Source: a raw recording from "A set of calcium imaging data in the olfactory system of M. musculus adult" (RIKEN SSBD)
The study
The authors use in vivo two-photon GCaMP imaging at several levels of the olfactory system (sensory neurons, their axon terminals in glomeruli, mitral/tufted cells) to compare activity during nasal airflow and during odors at several dilutions.

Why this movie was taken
It is one trial of a concentration series that also includes octylamine, other dilutions of the same odor and a blank. The animal is a living, tracheotomized adult mouse with artificial sniffing, one cycle per 0.6 s (inferred). GCaMP3 is in mitral/tufted cells; the signal is thought to come from their dendrites in glomeruli (inferred). Odor: 'Pna', probably phenethylamine, 1:100 (from the file label). Stimulus times are not recorded; onset is inferred at about 55 s, offset is unknown. Both panels show the same 509 x 24 µm strip. Top: gray fluorescence. Bottom: dF/F against the mean of 48-53 s, 4 µm blur; black no change, red +30%, yellow +80%, white +150% or more, blue -25%, cyan -50%. 207 frames, 0.106 s apart, each the mean of 3 scans, covering 48.0-69.8 s of a 73 s recording. No motion or bleaching correction, so movement or drift can mimic signal.

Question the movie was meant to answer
Does fluorescence along the strip change around the odor period or with the sniff cycle, and if so where, when and in which direction?

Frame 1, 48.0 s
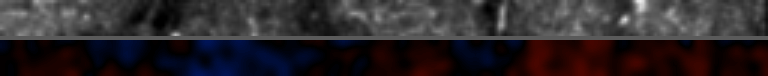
Mitral and tufted cells, the output neurons of the olfactory bulb, each send an apical dendrite into a single glomerulus. There the dendritic tuft receives glutamate from the axons of sensory neurons that all express one odorant receptor. Periglomerular and short-axon cells add inhibition within and between glomeruli, so odor can raise or lower a tuft's calcium. GCaMP3 reports that calcium, brightening with spikes and dendritic depolarization and decaying over several hundred milliseconds. In other work, airflow alone can drive sensory neurons, partly through their mechanosensitivity, and imposes a sniff rhythm on the bulb. This trial asks how an odor, probably phenethylamine, alters activity already paced by artificial sniffing.

At present the tufts are in their pre-odor state. The strip shows mottled neuropil, probably several glomeruli's dendrites, broken by dark gaps that may be vessels or spaces between glomeruli. Calcium signal is slightly above the baseline mean in broad stretches toward one end and slightly below it in a stretch nearer the other. These regional differences are modest, and could reflect glomeruli at different points of the sniff cycle, but a single frame cannot separate that from spontaneous activity, noise or slight tissue movement.

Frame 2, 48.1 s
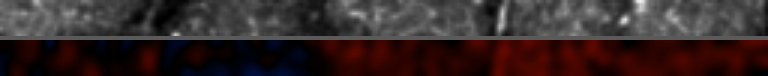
Calcium-dependent fluorescence in the dendritic tufts edges up along much of the strip within about 0.1 s, still well before the inferred odor onset. The stretch that was below baseline moves back toward it but stays slightly low. From mid-strip to the far end, the neuropil now sits modestly above baseline almost without a break, including the patch beside the bright process that was slightly low before.

A small rise shared by neighbouring tufts would fit a common input, probably airflow-driven sensory neurons releasing glutamate in many glomeruli at once, and GCaMP3 can begin to brighten this quickly. The process itself brightens by about 10%, so it may be a dendrite taking part in the same rise. Landmarks keep their places to within a few tenths of a micrometre, which makes sideways tissue movement an unlikely cause, though a slight focal shift with breathing or pulse could still contribute. A sniff-driven response should recur about every 0.6 s, which one step cannot show.

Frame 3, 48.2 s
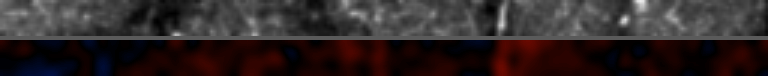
The tufts are passing through a small rise at different times. Between the mid-strip dark gap and the bright process, and on to the far end, calcium signal slips back from 0.1 s ago but remains 2-4% above baseline. Neuropil between the two dark gaps does the opposite, climbing from just below baseline to about 4% above it, while the near end dips slightly below. The process and the neuropil just beside it stay the most raised, near 10%.

Mismatched changes like these do not rule out one airflow-driven input. Glomeruli can follow the same sniff at different phases, because airflow reaches different receptor neurons at different times and local circuits delay some tufts more than others. Noise can add to steps this small. The partial decline is also slow enough for a calcium indicator that takes several hundred milliseconds to dim. A repeat of the same order on later sniffs would separate a rhythm with regional phases from chance.

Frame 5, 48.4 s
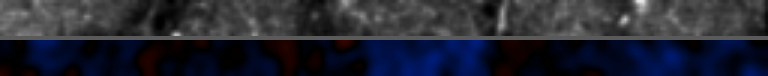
Calcium signal in the tufts falls over about 0.2 s from slightly above the pre-odor mean to slightly below it along most of the strip. The decline is clearest between the mid-strip dark gap and the bright process, where neuropil roughly 80 µm wide, about the width of one mouse glomerulus, drops almost as a block. The raised signal at the process also fades, leaving only small patches above baseline.

Most tufts were still weakly raised at 48.2 s, so the fall spans several frames, which makes a calcium contribution plausible. One possibility is that sensory drive wanes between sniffs, with tufts of one glomerulus falling together. Because the baseline averages many sniffs, a dip below it need not mean active inhibition. Slight focal movement could also dim the strip, so recurrence every 0.6 s remains the test.

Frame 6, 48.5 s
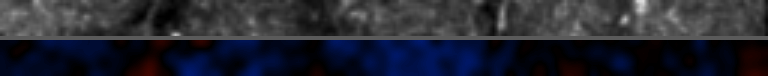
The tufts between the mid-strip dark gap and the bright process stay below the pre-odor mean for a second frame, and the dip now reaches closer to that gap. Persistence across one glomerulus-sized stretch makes pixel noise a poor explanation. It would fit mitral and tufted dendrites sharing a trough in sensory input, with calcium still being cleared, although a focal shift could also last this long.

Other regions do not follow in step. Neuropil between the two dark gaps slips slightly below baseline, while much of the far end returns close to it, with a small raised patch at its edge. Different glomeruli could be at different sniff phases, but these shifts are little larger than the earlier frame-to-frame changes. The raised spot at the other dark gap probably says little about activity, since low resting fluorescence there exaggerates dF/F. Nearly one inferred sniff has passed, so recurrence can be tested next.

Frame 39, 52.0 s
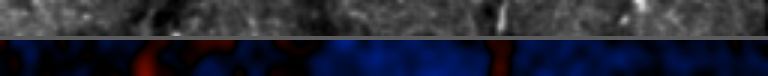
The dendritic tufts follow a steady airflow rhythm before odor. Between the mid-strip dark gap and the bright process, calcium signal rises and falls about 6% either side of its mean every 0.6 s, from 48.5 s through six sniffs to now, with no lasting change. The latest cycle runs from about 5% below baseline at 51.5 s, to about 5% above it at 51.7 s, to a trough near 8% below at 52.0 s. Recurrence at the artificial sniff rate fits rhythmic, airflow-driven glutamate release. In other work, airflow alone drives sensory axons in about half of glomeruli, and mitral dendrites in even more [PMC13116878].

The tufts share the rhythm but not its phase: the far end leads by about 0.06 s and neuropil between the dark gaps lags by about 0.15 s. The stretch just beyond the process pulses about half as strongly and stays mostly low in the latest cycle. The bright process pulses with the tufts beside it, as a dendrite of the same glomerulus would. Landmarks do not shift with the sniff, so sideways movement cannot explain the pulses; a small focal component remains possible.

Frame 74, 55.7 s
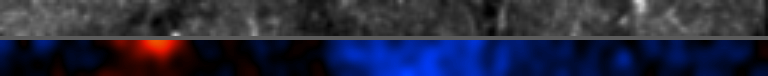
The tufts between the mid-strip dark gap and the bright process have shifted to a lower calcium state. Their sniff pulses recurred until a last peak at about 54.7 s. The next pulse then failed to appear: signal has slid steadily since 55.0 s to about 17% below the pre-odor mean, near 20% in the most affected neuropil. Near the inferred odor onset, odor-driven periglomerular and short-axon cells may be inhibiting these tufts, or their own sensory input may have weakened. Losing the airflow rhythm along with the mean fits either. Beyond the process, tufts are also mostly low, by 5-10%.

Neuropil between the dark gaps rises modestly at 55.4-55.5 s and then falls back, so sniff-linked modulation continues there. At the first dark gap a patch brightens from 55.2 s to roughly 40% above baseline. Dim resting fluorescence exaggerates that percentage, but the rise is also large in absolute brightness, so local excitation is likely. Landmarks hold their places and regions change in opposite directions, which argues against sideways drift and bleaching. The process itself dims along with the tufts it pulsed with. In the no-odor trial of this series the same tufts dip less, from about the same time, so part of the suppression may come from the switch in air stream; odor-specific suppression remains provisional.

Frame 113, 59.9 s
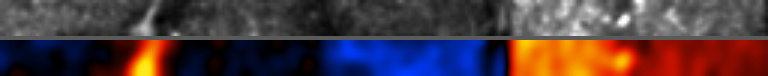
Odor now probably drives one group of tufts strongly while its neighbor stays suppressed. Beyond the bright process, a stretch about 80 µm wide, the size of one glomerulus, stayed near or slightly below baseline until about 57.5 s. It then climbed in sniff-sized steps to a peak averaging about 65% above baseline at 59.6 s, and is near 50% now; its dendritic mesh stands out. Other tufts responded sooner: neuropil between the dark gaps pulsed to about 15% from 55.9 to 57.8 s and then waned, and the far end has built up in pulses since 55.9 s to 20-25%. The excited stretch peaks after the far end within each sniff, suggesting odor input arrives in sniff-timed bursts on top of sustained calcium.

Across the sharp border, the tufts remain about 17% below baseline and have almost lost their sniff modulation. Their suppression began more than 2 s before the strong neighbor's excitation, so that excitation cannot have started it; other glomeruli acting through periglomerular or short-axon cells could, as could reduced sensory input. Landmarks hold their places, so drift is an unlikely explanation.

At the first dark gap a distinct process, probably a labelled dendrite, brightens from about 57.5 s and stays bright throughout the sniff. The same process brightens in the other odor trials of this series but not in the no-odor trial, so its rise is odor-evoked rather than a change of focus.

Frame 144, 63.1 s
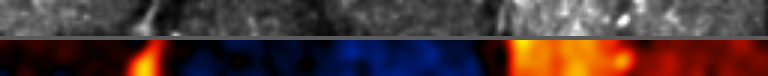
The suppressed tufts are recovering while their neighbor stays strongly excited. Between the mid-strip dark gap and the bright process, calcium signal stays 16-17% below the pre-odor mean until about 61.7 s. Sniff pulses then return within one cycle, and the average climbs to about 10% below. The far end changes at nearly the same moment: it gives one enlarged pulse, near 50% above baseline at 61.1 s, then drops back to about 20%. Together these changes suggest that odor delivery ended around 61-62 s. In the no-odor trial the same tufts come out of their weaker dip near 61.5 s, which fits a scheduled switch in air stream.

The excited stretch does not follow that switch. It still swings from about 70% above baseline at 62.7 s to about 43% at 63.0 s, and its peaks at 59.6 and 62.7 s are five sniffs apart. Odor may be lingering in the nose or mucus, or receptors sensitive to it may still be firing. Suppression that eases while this neighbor stays excited argues against inhibition simply proportional to that neighbor's activity; release from inhibition driven elsewhere, or return of the tufts' own airflow input, fits better.

The dendrite at the first dark gap dims by about half around 61 s and rises again, and neuropil between the dark gaps dips to about 5% below baseline. The border process had already returned most of the way to baseline by 60 s, before the tufts it used to pulse with.

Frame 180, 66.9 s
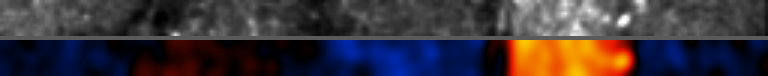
Odor-evoked excitation has narrowed to one glomerulus-sized group of tufts. The stretch beyond the border process still swings within a sniff, from roughly 30% above baseline at 66.6 s to about 53% at 66.8 s, so sniff-timed input probably continues. Its peaks have declined only from about 70% to the low 50s since 62.7 s, but its troughs have fallen from about 43% to 28%, so the sustained part is fading while the pulse keeps its size. Elsewhere excitation has gone: the far end falls steadily from about 20% above baseline to slightly below it, and the dendrite at the first dark gap, bright until about 65 s, has faded almost to baseline.

Odor is probably washing out, with a sensitive receptor population still driving the persistent tufts. Alternatively, some inputs adapt faster. The dendrite's strong response faded too, so initial strength alone does not predict persistence.

The formerly suppressed tufts keep their partial recovery: they pulse with each sniff between about 13% and 4% below the pre-odor mean, at less than half their pre-odor swing. Airflow input is evidently reaching them again, but inhibition or weakened drive has not fully lifted. Neuropil between the dark gaps rises slightly above baseline at 66.8-66.9 s, arguing against uniform bleaching.

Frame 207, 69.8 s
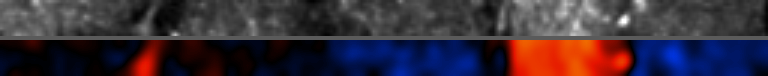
The most strongly excited tufts are losing their odor-evoked calcium but still follow the sniff. Their signal falls from about 41% above baseline at 69.3 s to 18% at 69.6 s, then regains about 34% by 69.8 s. Successive troughs have dropped steadily, from about 28% at 66.6 s to 18% now, while each pulse still adds about 23-25 points. Fast recovery after a slower fall suits a burst of receptor input followed by calcium clearance. Falling troughs under nearly constant pulses suggest that sustained drive is fading, through odor washout or adaptation, while each sniff still recruits input.

The far-end tufts, excited earlier, now sit about 10% below baseline, lower than they were before odor, possibly inhibited or with reduced input. They end low in the other odor trials of this series too, and less so without odor, so this is not bleaching alone. The formerly suppressed tufts still pulse between about 13% and 4% low, so neither region has fully reset.

The dendrite at the first dark gap had dropped to baseline by 67.2 s and has brightened again since about 68 s, to 20-25%, with little sniff modulation. Surrounding landmarks have not moved, so slow, repeated bouts of activity in this dendrite are likelier than a change of focus.

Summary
Mitral and tufted dendrites receive glutamate from receptor-specific sensory axons in glomeruli, where local interneurons add inhibition. GCaMP3 reports the resulting calcium. Before odor, most tufts pulsed at the 0.6 s sniff rhythm by 3-6% either side of their mean, with regional phases: the far end led and neuropil between the dark gaps lagged.

From about 55.0 s, tufts between the mid-strip gap and the border process lost this rhythm and fell to 17-19% below baseline. Neuropil between the gaps pulsed to about 15% until 57.8 s, and the far end built up gradually. Beyond the border process, one glomerulus-sized group stayed near baseline until about 57.5 s. It then climbed in steps over several sniffs to peaks near 70% at 60-63 s, pulsing throughout. This suits sniff-timed receptor input adding to slowly cleared calcium. At 61-62 s the far end gave one enlarged pulse of about 50% and declined, and the suppressed tufts regained their pulses and half recovered; odor probably ended then. The strong group outlasted that switch, waning to troughs of 18% at 69.6 s. The far end finished about 10% below baseline and the suppressed tufts 4-13% below.

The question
Largely yes. Fluorescence follows the sniff cycle before odor: pulses recur every 0.6 s, well above noise, with no matching sideways movement. Around the odor period there is a lasting increase beyond the border process (57.5-69.8 s), smaller and shorter increases at the far end and between the gaps, a slow increase in a dendrite at the first dark gap, and a decrease between the mid-strip gap and the border process (deep 55.2-61.7 s, partial afterwards).

Other trials of the series support an odor response. The large, lasting increases beyond the border process and in the gap dendrite recur at the two weaker dilutions and with octylamine. In the no-odor trial the dendrite stays flat and the strong group shows only brief pulses to about 20%. The suppressed tufts dip without odor too, by about 8-10% and with pulses kept, so part of their decrease probably comes from a change in air stream. Stimulus times are unrecorded and each condition was checked in one trial, so exact latency and dose dependence stay open.

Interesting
1. Suppression led strong excitation by about 2.5 s, so the strong neighbor cannot have started it. At weaker dilutions excitation came later still (about 59 and 61 s), while suppression began at nearly the same time. Tufts could be inhibited through glomeruli outside the strip, or lose airflow-driven input. In other work, suppressed mitral and tufted calcium was nearly always accompanied by suppressed glutamate input [PMC8059884], which favors lost input. I am confident of the order, less of the cause. Imaging sensory terminals alongside the tufts, with recorded odor timing and local GABA receptor block, would separate these.

2. Sniff pulses outlasted much of the sustained signal: swings stayed near 23-29 percentage points while troughs fell from about 43% to 18%. Tonic drive or residual calcium may decline before phasic input does. Fairly sure of the pattern; changing the sniff rate and measuring glutamate release with iGluSnFR would test the cause.

3. The dendrite at the first dark gap responds slowly and almost without sniff pulses: it brightens from 57.5 s, dims by half near 61 s, recovers, reaches baseline near 67 s and rises again. Its first rise, dip and second rise recur in the other Pna trials but not in the no-odor trial, so activity is likelier than a focal shift. It may belong to a cell driven by summed network input rather than by each sniff. Moderately sure it is active, unsure of its identity; tracing it to its cell body would decide.

